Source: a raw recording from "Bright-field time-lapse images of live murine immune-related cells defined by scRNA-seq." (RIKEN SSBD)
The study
The depositors filmed single live mouse cells in bright field, then isolated each with an automated cell picker and profiled it by single-cell RNA sequencing, which gave its type. One set covers three cell lines (T cell, leukemia, hematopoietic progenitor); the other covers primary peripheral blood mononuclear cells (CD4+ T, CD8+ T and B cells).

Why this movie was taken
It is one of many recordings in a collection pairing live images with sequencing-defined types, and was not chosen for any event. It shows one primary CD8+ T cell; any other cell in view is of unknown type. Nikon Ti2-E inverted microscope, 20x objective, one focal plane, greyscale; brightness is optical contrast and depends on focus, not a reporter. 30 frames, 1 min apart, 0 to 29 min. The field is 32 x 32 µm, enlarged 4x (bicubic) from 100 x 100 pixels, so fine detail is limited; contrast is fixed and no frames were dropped or averaged. The crop appears re-centred on the cell (inferred), so travel cannot be read from position. No treatment, stimulus or control is recorded; medium, temperature and substrate are unknown.

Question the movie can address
What do the outline, shape and visible texture of this cell do over 29 minutes, if anything?

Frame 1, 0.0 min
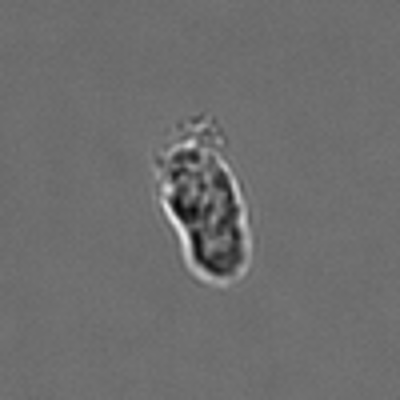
A CD8+ T cell is a small lymphocyte, mostly nucleus, wrapped in a thin layer of cytoplasm and an actin cortex under the membrane. In blood it is usually round. In other work, lymphocytes on a permissive surface or exposed to chemokine polarise: Rac and Arp2/3 drive branched actin that pushes out a thin front, while RhoA and myosin II contract the rear into a uropod, and the cell crawls in search of antigen. Here no stimulus is recorded, so the movie asks only whether this cell holds, changes or loses its shape over 29 minutes.

The cell is already polarised, not resting and round. It is about 13 µm long and 6 µm across, with a mild waist toward its narrower end. The broad end carries a faint, ragged fringe beyond the main body, probably thin ruffling lamella, whereas the narrow end is smooth and sharply bounded, as a contracted rear would be. Small blebs, retraction fibres or adherent fragments could also give that fringe, and one frame cannot say which way the cell is heading. The mottled interior probably combines nucleus and organelles, which cannot be separated without a label. The continuous, refractile border argues against lysis.

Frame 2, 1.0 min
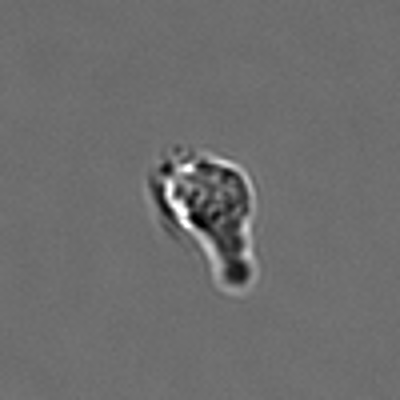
The CD8+ T cell has sharpened its polarity within a minute, going from a waisted oval to the hand-mirror shape typical of a crawling lymphocyte. The smooth rear, about 5 µm wide at first, has narrowed into a neck ending in a dark knob about 3 µm across, while the mottled contents now fill a rounded body about 7 µm wide. This fits a uropod: myosin II probably squeezed the rear cortex and pushed the nucleus and cytoplasm forward, which strengthens the earlier front-rear reading. The knob's smooth, dark look may partly mean that it has lifted out of focus; in other work the uropods of crawling lymphocytes are often detached from the surface (PMC8058417).

The ragged fringe at the broad end has shrunk, and a thin shelf now lies along one flank of the body. The cell has probably withdrawn one lamella and extended another to the side, perhaps beginning a turn, though a fold or a tilted edge could look similar. Such rapid, coordinated reshaping indicates an active cytoskeleton, but displacement remains unmeasurable here.

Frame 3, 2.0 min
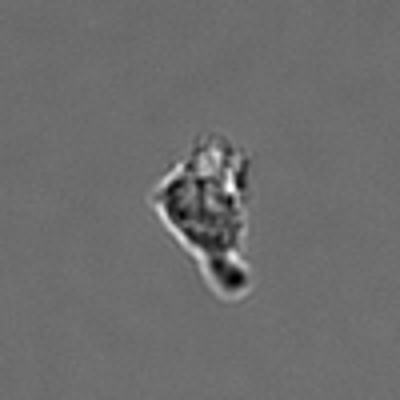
The CD8+ T cell keeps its rear but rebuilds its front. The dark knob persists at the same pole, now slightly elongated behind a sharp constriction, so a uropod is more likely than a passing bleb, probably held by continued RhoA-myosin II contraction, although two frames cannot show that it is stable. At the opposite end, a ragged, textured sheet now extends about 3 µm beyond the mottled body, with a small flap on the flank opposite the earlier shelf. Branched actin has probably collapsed in one lamella and regrown in another, as crawling T cells in other work do when they sample directions.

The earlier shelf is gone, so the turn I suggested toward that flank did not continue. That flank is now nearly straight and ends in an angular corner, perhaps cortex pulled taut between an adhesion and the uropod. The mottled contents have become wedge-shaped and reach closer to the knob, so the deformable nucleus and cytoplasm are probably being reshaped too, although focus could contribute to this appearance.

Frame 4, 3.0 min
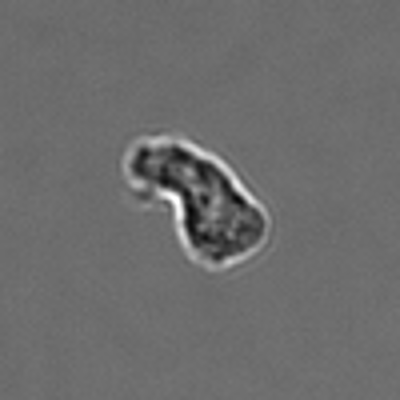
The CD8+ T cell has dismantled both of its specialised ends within a minute. The dark knob and its constriction are gone, as is the ragged sheet, leaving a smooth, bent body about 13 µm long. Myosin tension at the rear has probably relaxed, letting the knob's cytoplasm flow back into the body, while the branched actin of the lamella collapsed. The knob therefore lasted only about two frames. The outline now covers roughly 15-20% more area than a minute ago, so the cell has probably also flattened.

One end is now broad and rounded, about 6-7 µm across. The other is a blunt arm roughly 4 µm wide, pointing toward the side that bore the angular corner. Mottled contents fill both, so the arm is more than a thin sheet. It may be a new leading pseudopod or a newly narrowed rear, and a faint fleck beside its tip could be a small ruffle or a retraction remnant. With re-centring and one-minute gaps, rotation or turning cannot be separated from repolarisation. The continuous border still argues against lysis.

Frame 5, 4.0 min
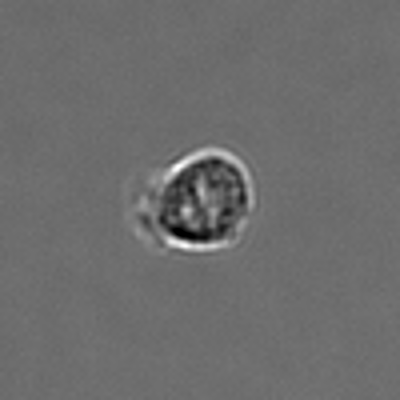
The CD8+ T cell has pulled in its arm and gathered itself into a compact body about 7-8 µm across, down from about 13 µm long a minute ago. Cortical actomyosin tension probably drew the arm's cytoplasm back while adhesions let go. The outline covers less area, so the cell has probably become taller rather than lost volume, although a long cell tipping upright would look similar.

The cell has not become a resting sphere. A faint, ragged fringe extends about 2-3 µm from the side where the arm and its fleck lay, probably thin lamella ruffling under Arp2/3-driven actin. This modestly favours the arm having been a leading protrusion, but retraction fibres left by its withdrawal would also fit. The opposite margin has a small, weakly bounded bump, perhaps a bleb or the remains of a rear. The mottled contents stay dense and confined, which argues against lysis despite the fainter border at these two places.

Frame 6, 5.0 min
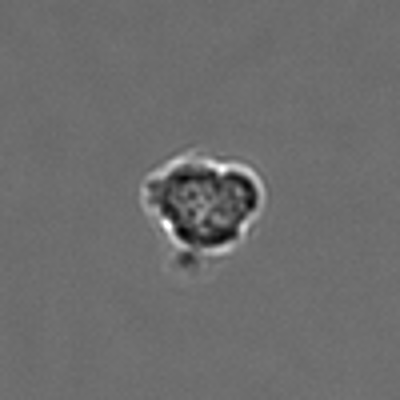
The CD8+ T cell has left its compact shape and now pushes out in several directions, with no single front or rear. Its outline has become lobed and about 10 µm long: a broad lobe bulges beyond a sharp notch, and a small, paler lobe about 2 µm wide sits near where the ragged fringe was. Local weakening of the contractile cortex would let pressure drive out such rounded bulges, while stiffer actomyosin could hold the notches. Competing Arp2/3-driven pseudopods would also fit, as would folds in the nucleus shaping the broad lobe.

The fringe itself is gone, so that lamella has probably collapsed or filled with cytoplasm. On another flank, a dark spot about 1 µm across with a faint skirt lies just outside a break in the bright border. It may be a new thin protrusion, a small uropod out of focus, or a stuck fragment. Early apoptotic blebbing could look similar, but the mottled contents stay enclosed and one frame of lobes is not enough to claim it.

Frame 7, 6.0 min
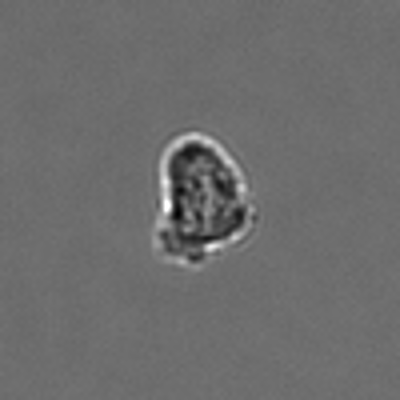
The CD8+ T cell has resolved its competing lobes into a single axis again. The broad lobe and its notch are gone, leaving a smooth, evenly bounded dome at one end and a flatter, irregular base at the other, about 11 µm from end to end. Cortical tension probably smoothed the bulges while protrusion became confined to one end, and the return to a simple outline within a minute argues against progressive apoptotic blebbing.

At a corner of the base, a thin, textured flap about 2 µm deep now has its own faint border. The dark spot seen a minute ago probably persists at this flap's edge, which favours a piece of the cell's own protrusion over a stuck fragment. The flap may be ruffling lamella, making the base the front, but a loosely attached, contracting rear would also fit. The earlier pale side lobe has either withdrawn or shifted into the flap. A tiny fleck at the other basal corner may be a second ruffle or a retraction remnant.

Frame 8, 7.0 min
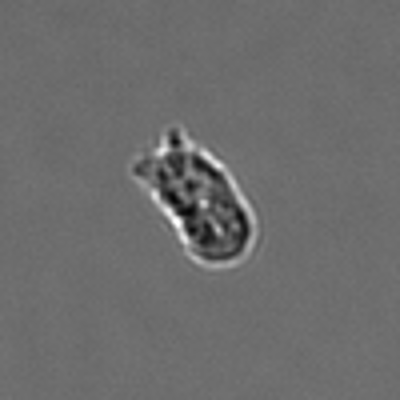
The CD8+ T cell has stretched back into a capsule about 12 µm long and 5-6 µm wide, and its irregular and smooth ends have swapped sides. The end that was a smooth dome now bears two small projections, while the former base, with its flap and fleck, has become an evenly rounded cap. The cell may have reversed its polarity, with the old flap collapsing under cortical tension as new actin-driven protrusions formed opposite. The whole cell may instead have swung round, and a one-minute gap with re-centring cannot decide between these.

The two projections differ. One is a stubby spike about 2 µm long with a dark core, probably cytoplasm in a narrow pseudopod or bleb; the other is a paler, pointed flap, more like thin lamella. If they are leading structures, two sites are competing at one front, but remnants of a contracting rear would also fit. The mottled contents fill the capsule, so the nucleus has probably elongated with the cell, and the smooth flanks argue against spreading apoptotic blebbing.

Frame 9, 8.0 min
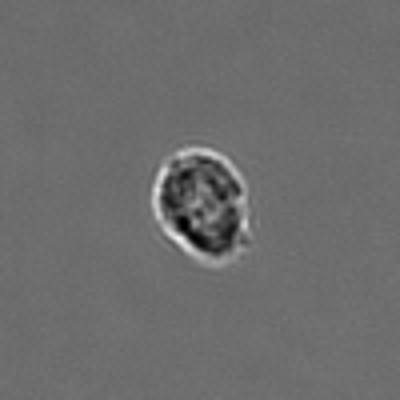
The CD8+ T cell has pulled in both projections and shortened from a capsule of about 12 µm to a smooth oval roughly 9-10 by 7 µm. Like the compaction at 4 minutes, this follows an elongated state within a minute. The cell therefore seems to alternate between stretching and gathering, probably as protrusive actin collapses and cortical actomyosin tension draws it together. The loss of the spike and flap shows they were short-lived, and neither became a lasting front.

The body has widened as it shortened, so the mottled contents, probably including the nucleus, were redistributed rather than lost. A shallow dent now marks one flank, and a tiny ragged tag, about 1 µm across, sits between it and the narrower end. The tag could be a new ruffle, a small bleb or a retraction remnant. The smooth, nearly continuous border again argues against lysis or spreading apoptotic blebbing, but which end leads is unclear.

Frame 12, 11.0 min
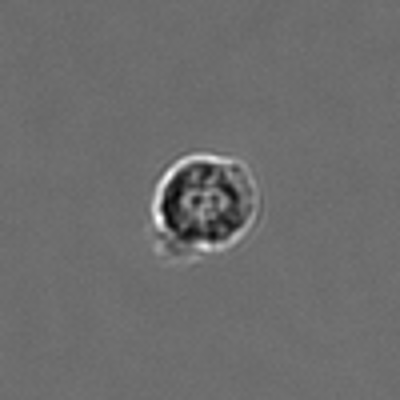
The CD8+ T cell finished gathering itself into a near-sphere about 8 µm across by 9 minutes, stayed compact at 10, and is now breaking symmetry again. Cortical actomyosin probably held it round while protrusion was weak or spread evenly, although rounding could also reflect lost adhesion. This pause outlasts the compaction at 4 minutes, so the cell's stretching and gathering do not follow a fixed rhythm. The slightly angular outline at 10 minutes suggests that the cortex was already uneven.

By 11 minutes the cell has put out a ragged flap about 4 µm wide and 1-2 µm deep, probably ruffling lamella. Nearly opposite, a paler crescent separates the dense contents from a thin, smooth border. It may be a broad bleb or organelle-poor pseudopod, so two sites may be competing, with no clear front yet. The main contents remain compact and probably include a rounded nucleus. The recovery from compact rounding to localised protrusions argues against progressive collapse.

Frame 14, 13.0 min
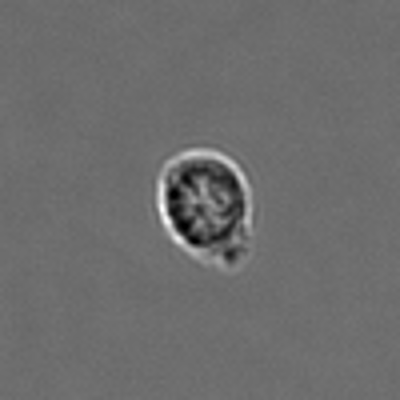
The CD8+ T cell has let both competing sites fail and settled on one new axis. By 12 minutes the ragged flap had collapsed, leaving a nearly round body about 8 µm across. The pale crescent had become narrower and speckled, as if cytoplasm were flowing into it, which fits a bleb or pseudopod refilling as the cortex re-forms.

A minute later the cell is a teardrop about 10 µm long. The crescent is gone, and a tapered pole has formed on the margin between the two former sites, holding a dark spot about 1 µm across behind a faint border. The weak border is more like the cell's earlier flaps than the sharply outlined knob at 1-2 minutes, so this is probably a new thin pseudopod. A small uropod would also fit, since in other work the uropods of mouse CD8+ T cells collect organelles (PMC13503823) and the smooth opposite end shows no lamella to mark it as the front. The dense contents remain a compact oval outside this pole, so the nucleus has probably not entered it.

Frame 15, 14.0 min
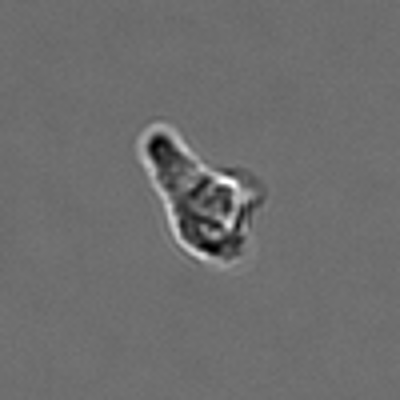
The CD8+ T cell has broken out of its rounded phase and repolarised strongly, stretching in one minute from a teardrop about 10 µm long to a hand-mirror shape of about 13 µm, much like its form at 1 minute. The formerly smooth, rounded end is now a sharply bounded arm about 3-3.5 µm wide with a dark tip, probably a uropod squeezed by myosin II. The opposite end is broad, with thin, ragged folds reaching about 2 µm beyond a bright, angular edge of the thicker body, probably lamella ruffling under Arp2/3-driven actin.

If the cell has not swung round, this end includes the former tapered pole, which strengthens the reading of that pole as a new pseudopod rather than a small uropod. The compact oval of contents has become streaked and angular, so the nucleus has probably been deformed, although flattening or a focus change could contribute. This coordinated polarity argues against apoptotic blebbing; travel remains unmeasurable.

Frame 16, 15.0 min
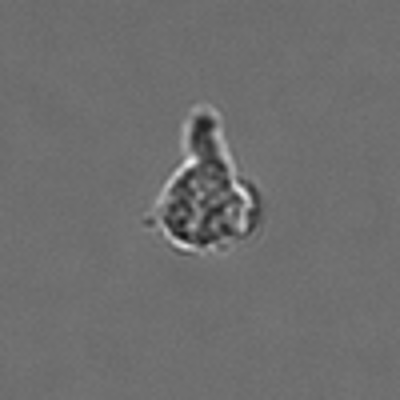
The CD8+ T cell keeps its hand-mirror polarity but separates body from tail more sharply. The arm has narrowed to about 2.5-3 µm and still ends in a dark tip, while the mottled contents have gathered into a rounded body about 7 µm wide. Myosin II has probably squeezed the rear and pushed the nucleus and most organelles forward, supporting the uropod reading, as at 1 minute. The arm's softer border suggests it has partly lifted from the focal plane. The arm has also swung relative to the field, so the cell may be turning.

The ragged folds have given way to a smooth, thin crescent about 1 µm wide on one flank, probably the remnant of that lamella, though a shallow bleb would also fit. On the opposite flank, a tiny speck lies beside a weak stretch of border; it could be a fine ruffle, retraction remnant or debris. The streaked interior has become granular again, so its earlier distortion was reversible or partly due to focus.

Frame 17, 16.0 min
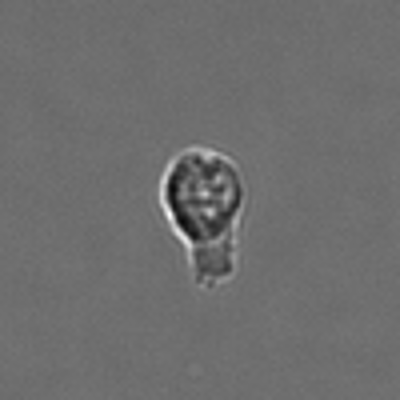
The CD8+ T cell has drawn in its dark-tipped arm and now extends a different kind of protrusion from the opposite end, giving a light-bulb shape about 11 µm long. The new extension is about 3.5 µm long and wide, paler and more evenly textured than the arm, with a small ragged tip. It is probably a thin, organelle-poor pseudopod driven by branched actin, while actomyosin contraction returned the arm's cytoplasm to the body.

If the cell kept its orientation, the rear withdrew as a front extended, which is the shape change of a crawling step and fits the uropod reading of the arm. It does not show that the cell moved: in other work naive T cells can polarise for minutes on the spot without displacement (PMC10562802). The cell could instead have swung round, with the arm spreading and flattening into this extension.

The side crescent and speck are gone, so neither became a lasting front. The dense contents, probably mostly nucleus, form a smooth oval about 7.5 by 6.5 µm, sharply separated from the pale extension, so the nucleus has probably not entered it.

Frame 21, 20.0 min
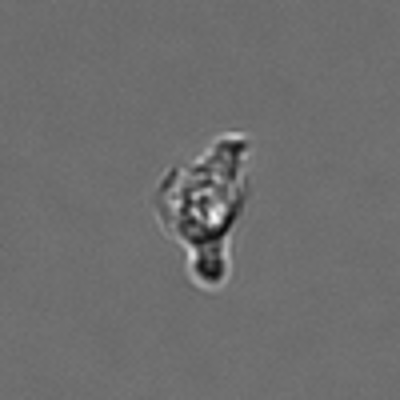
The CD8+ T cell has abandoned its pale extension, rounded up for about three minutes, then repolarised abruptly. By 17 minutes the extension had gone into a body nearly 8 µm across, so that pseudopod did not become a lasting front. At 18 minutes one pole was slightly angular, and by 19 its margin was ragged and beaded, probably ruffling actin or small blebs, while the opposite pole stayed smooth.

Within the next minute the cell stretched to about 12 µm. The smooth pole became a narrow neck and dark knob, probably a myosin-squeezed uropod like that at 1-2 minutes, and the ragged pole a tapered, folded process. A faint sheet on one flank may be a second lamella. Front-like activity therefore appeared before the rear, and the axis may have reversed since 16 minutes, unless the cell swung round. The crumpled interior probably reflects a deformed nucleus, partly focus. Recurrent, reversible rounding argues against apoptosis.

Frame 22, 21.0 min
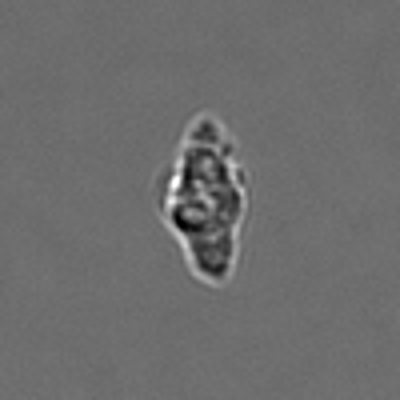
The CD8+ T cell keeps its long axis but relaxes the pinch at its rear, going from a necked shape to a spindle about 13 µm long and 6 µm wide. The neck has filled out and the dark knob has become a tapered tail about 3-4 µm wide with mottled contents. Myosin II tension around the neck has probably eased, letting cytoplasm flow back into the tail. The sharply constricted uropod was therefore brief, as at 1-2 minutes, although a change in focus could soften the knob's dark look.

At the opposite end, the folded process has been replaced by a pointed cap about 3 µm deep, set off from the dense body by a bright boundary. It is probably a pseudopod that the nucleus has not entered. The flank sheet has shrunk to a faint rim, and small dark tags on the other flank may be ruffles or retraction remnants. The dense contents have lengthened with the body, so the nucleus is probably stretched too. With both ends tapered, front and rear are less certain.

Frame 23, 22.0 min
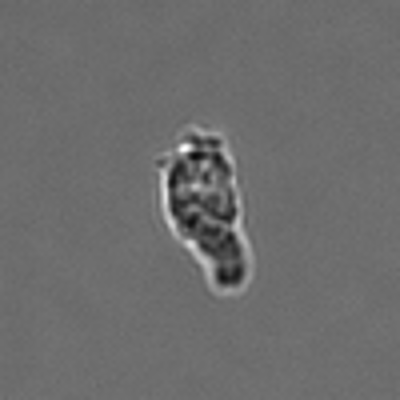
The CD8+ T cell has turned its two-tapered spindle back into a hand-mirror shape at nearly the same length, about 13 µm. The tapered tail has become a smooth, bent arm about 3-3.5 µm wide with a dark tip, while most contents sit in a blunt body about 6 µm across. Myosin II has probably tightened the rear again, making the ends easier to tell apart than a minute ago. The easing at 21 minutes was therefore brief, though this arm is less pinched than the neck and knob at 20. Its mottled contents show that cytoplasm, perhaps with organelles, still fills it.

At the opposite end, the pointed cap has shortened to about 2 µm and split into two small lobes, probably a pseudopod collapsing into ruffles. The flank sheet and dark tags are gone. A new tag about 1 µm long at the body's shoulder may be a ruffle or retraction remnant. A bright oblique line between body and arm may mark the nucleus's rear edge or a fold in it.

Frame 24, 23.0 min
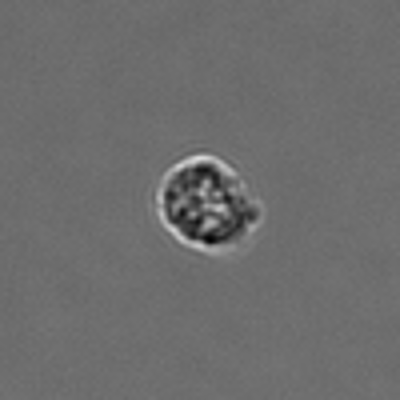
The CD8+ T cell has collapsed its hand-mirror shape within a minute, drawing in both the dark-tipped arm and the two front lobes to become a nearly round body about 8 µm across. Cortical actomyosin probably pulled the ends together as protrusive actin disassembled and adhesions let go. The smaller outline suggests that the cell became taller, although an elongated cell tipping upright would look similar. Like the earlier compactions, this followed a stretched state directly, so the strengthened rear at 22 minutes did not stabilise polarity.

The cell is not uniformly round: one side carries a small dark bud, its core about 1 µm across, with a faint border and a weakly bounded margin beside it. It may be the last of the arm, a small bleb or a new ruffling protrusion. The oblique line is gone and the contents are coarsely granular. That does not settle what the line was, because a nuclear fold could have relaxed, or the arm's cytoplasm could have been drawn in from behind the nuclear edge. The smooth, continuous border elsewhere argues against lysis.

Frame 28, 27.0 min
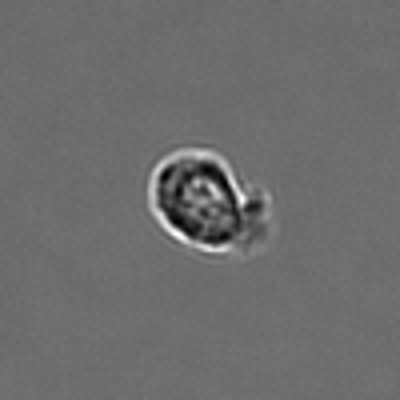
The CD8+ T cell completed its rounding, then restarted protrusion from changing sides. By 24 minutes the dark bud was gone, leaving a smooth body about 8 µm across. The bud was therefore brief, more likely a last piece of the arm or a small bleb than a lasting new front. At 25 minutes one margin became weak and beaded, probably early ruffling where cortical tension had eased.

A minute later the cell was about 10-11 µm long, with a ragged fringe on the opposite side and a smooth dome facing it. Now the ragged margin is back on the first side, a thin sheet about 5 µm wide and 2-2.5 µm deep containing a dark core. Two polarity reversals, or the cell swinging round, could explain this.

The sheet is probably branched-actin lamella, though a loosened rear would also fit. A bright boundary separates it from the compact oval of contents, so the nucleus has probably not entered it. Renewed protrusion again argues against progressive apoptosis.

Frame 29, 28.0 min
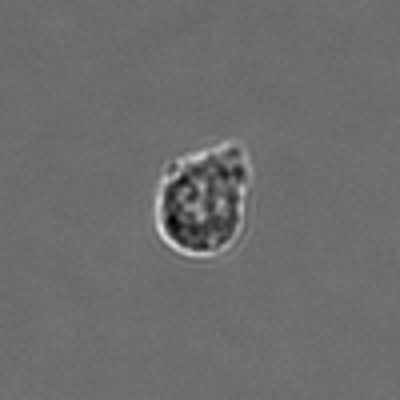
The CD8+ T cell has lost the broad, ragged sheet and is now a rounded body with one flattened, angular side, about 9 µm long and 7 µm wide. The sheet's branched actin probably collapsed, or cytoplasm flowed into it. A pointed corner with two dark granules now lies next to the sheet's former site, bounded by a continuous border and merging with the mottled contents. The sheet may have shifted along the margin and thickened into a pseudopod, or the whole cell may have swung round.

At the other end of the flat side, about 5-6 µm away, a pocket roughly 1 µm across sits outside a bright inner boundary, probably a small bleb or new ruffle. Cortex pulled taut between two adhesions could make the side between them straight, though adhesion is not visible here. The opposite pole is a smooth dome with no uropod, so the cell has uneven protrusion but no established crawling axis. The contents look more evenly granular, perhaps from flattening or a small focus change.

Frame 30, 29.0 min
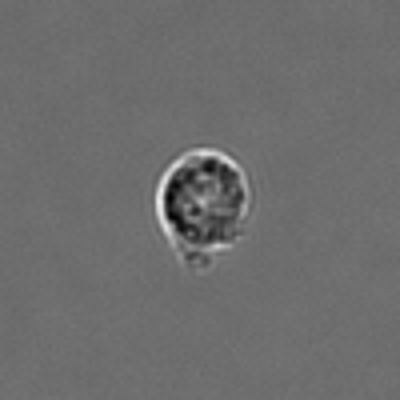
The CD8+ T cell has again swapped its irregular and smooth sides, ending the movie as a nearly round body about 7.5-8 µm across with one small protrusion. The flat side, its granular corner and its pocket have become a smooth, sharply bounded dome, probably as cortical actomyosin rounded that margin. The former dome now carries a faint flap about 3 µm wide and 2 µm deep, with a dark, ring-like core. This is probably a new lamella or small bleb, and a bright boundary separates it from the dense contents, so the nucleus has probably not entered it. Beside it, the border is interrupted next to a tiny tag, perhaps early ruffling. As at 26-27 minutes, the cell may instead have swung round, carrying a remodelled corner with it.

Over 29 minutes the cell stretched, rounded and restarted protrusion repeatedly, but no polarised shape lasted more than a few minutes. The reversibility argues against progressive apoptosis; whether the cell crawled, and what drove it, remain unknown.

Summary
A CD8+ T cell balances two actin systems. In other work, branched actin pushes out a thin front, while myosin II contracts the cortex and rear. When one site dominates, the cell elongates; when none does, cortical tension rounds it. These molecules are inferred here.

The cell began polarised, about 13 µm long, with a ragged end and, at 1-2 minutes, a dark, uropod-like knob. It gathered to 7-8 µm at 4 minutes, became lobed at 5, and stretched to 12 µm at 7. It was nearly round at 9-10, tried two sites at 11, and formed a tapered pole at 13. It took a hand-mirror shape at 14-15, extended a pale protrusion at 16, and rounded at 17-19. It elongated again at 20-22 and rounded at 23-25. Weaker protrusions at 26-28 then shifted around the margin, and it ended nearly round with one small flap.

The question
The movie answers the question clearly for outline and shape. The cell is never fixed: it alternates between elongated, two-ended forms (0-3, 7, 14-16 and 20-22 minutes) and compact ones (4, 8-10, 12, 17-19 and 23-25), often switching within a minute. Its length ranges from about 8 to 13.5 µm and its length-to-width ratio from about 1.05 to 2.2. Small protrusions come and go throughout. The shapes at 1, 5, 10, 16, 21 and 29 minutes show the range. In the same collection, a second CD8+ T cell also switches between long and round forms, whereas a third CD8+ T cell and a B cell stay mostly round, so this behaviour is neither unique to this cell nor shared by all.

Texture is answered only partly. The mottled contents changed between granular, streaked and folded, but focus and cell thickness could contribute, and the nucleus is unlabelled. Recurrent recovery and a mostly continuous border argue against lysis or progressive apoptosis; another CD8+ T cell in the collection that looks ruptured has a pale, swollen envelope that stays put, quite unlike this one. Travel, true front direction and cause are not answered.

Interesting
1. Polarity is transient, without a detectable rhythm. Stretched forms at 7, 14, 20 and, weakly, 26 minutes look evenly spaced, but over all 30 frames the shape shows no periodicity beyond chance. Unsteady adhesion or a weak stimulus could explain it: human naive T cells grip ICAM-1 only intermittently, and serum makes some polarise for minutes on the spot (PMC10562802). Confidence is low, since neither substrate nor stimulus is known. Imaging adhesion by interference reflection at 5-10 second intervals, with and without serum or chemokine, would test it.

2. The front may form before the rear. Ragged or tapered margins at 13 and 18-19 minutes preceded the arm at 14 and the knob at 20. Confidence is low, because similar margins at 4-6, 11 and 26-28 minutes were not followed by a knob or arm, and the cell may have rotated. Imaging actin and myosin reporters with a nuclear marker would establish the order.

3. A dark spot about 1 µm across recurs outside the dense contents at 5, 13, 23 and 27 minutes, with a smaller ring-like core at 29. It could be an organelle cluster, since mouse CD8+ T cells gather endo-lysosomes in the uropod (PMC13503823). Here, however, the spots sit in flaps or buds with weak borders rather than in the sharply outlined arms, so unrelated blebs or ruffles are at least as likely. Confidence is low; mitochondrial and lysosomal dyes with z-stacks would help distinguish these.

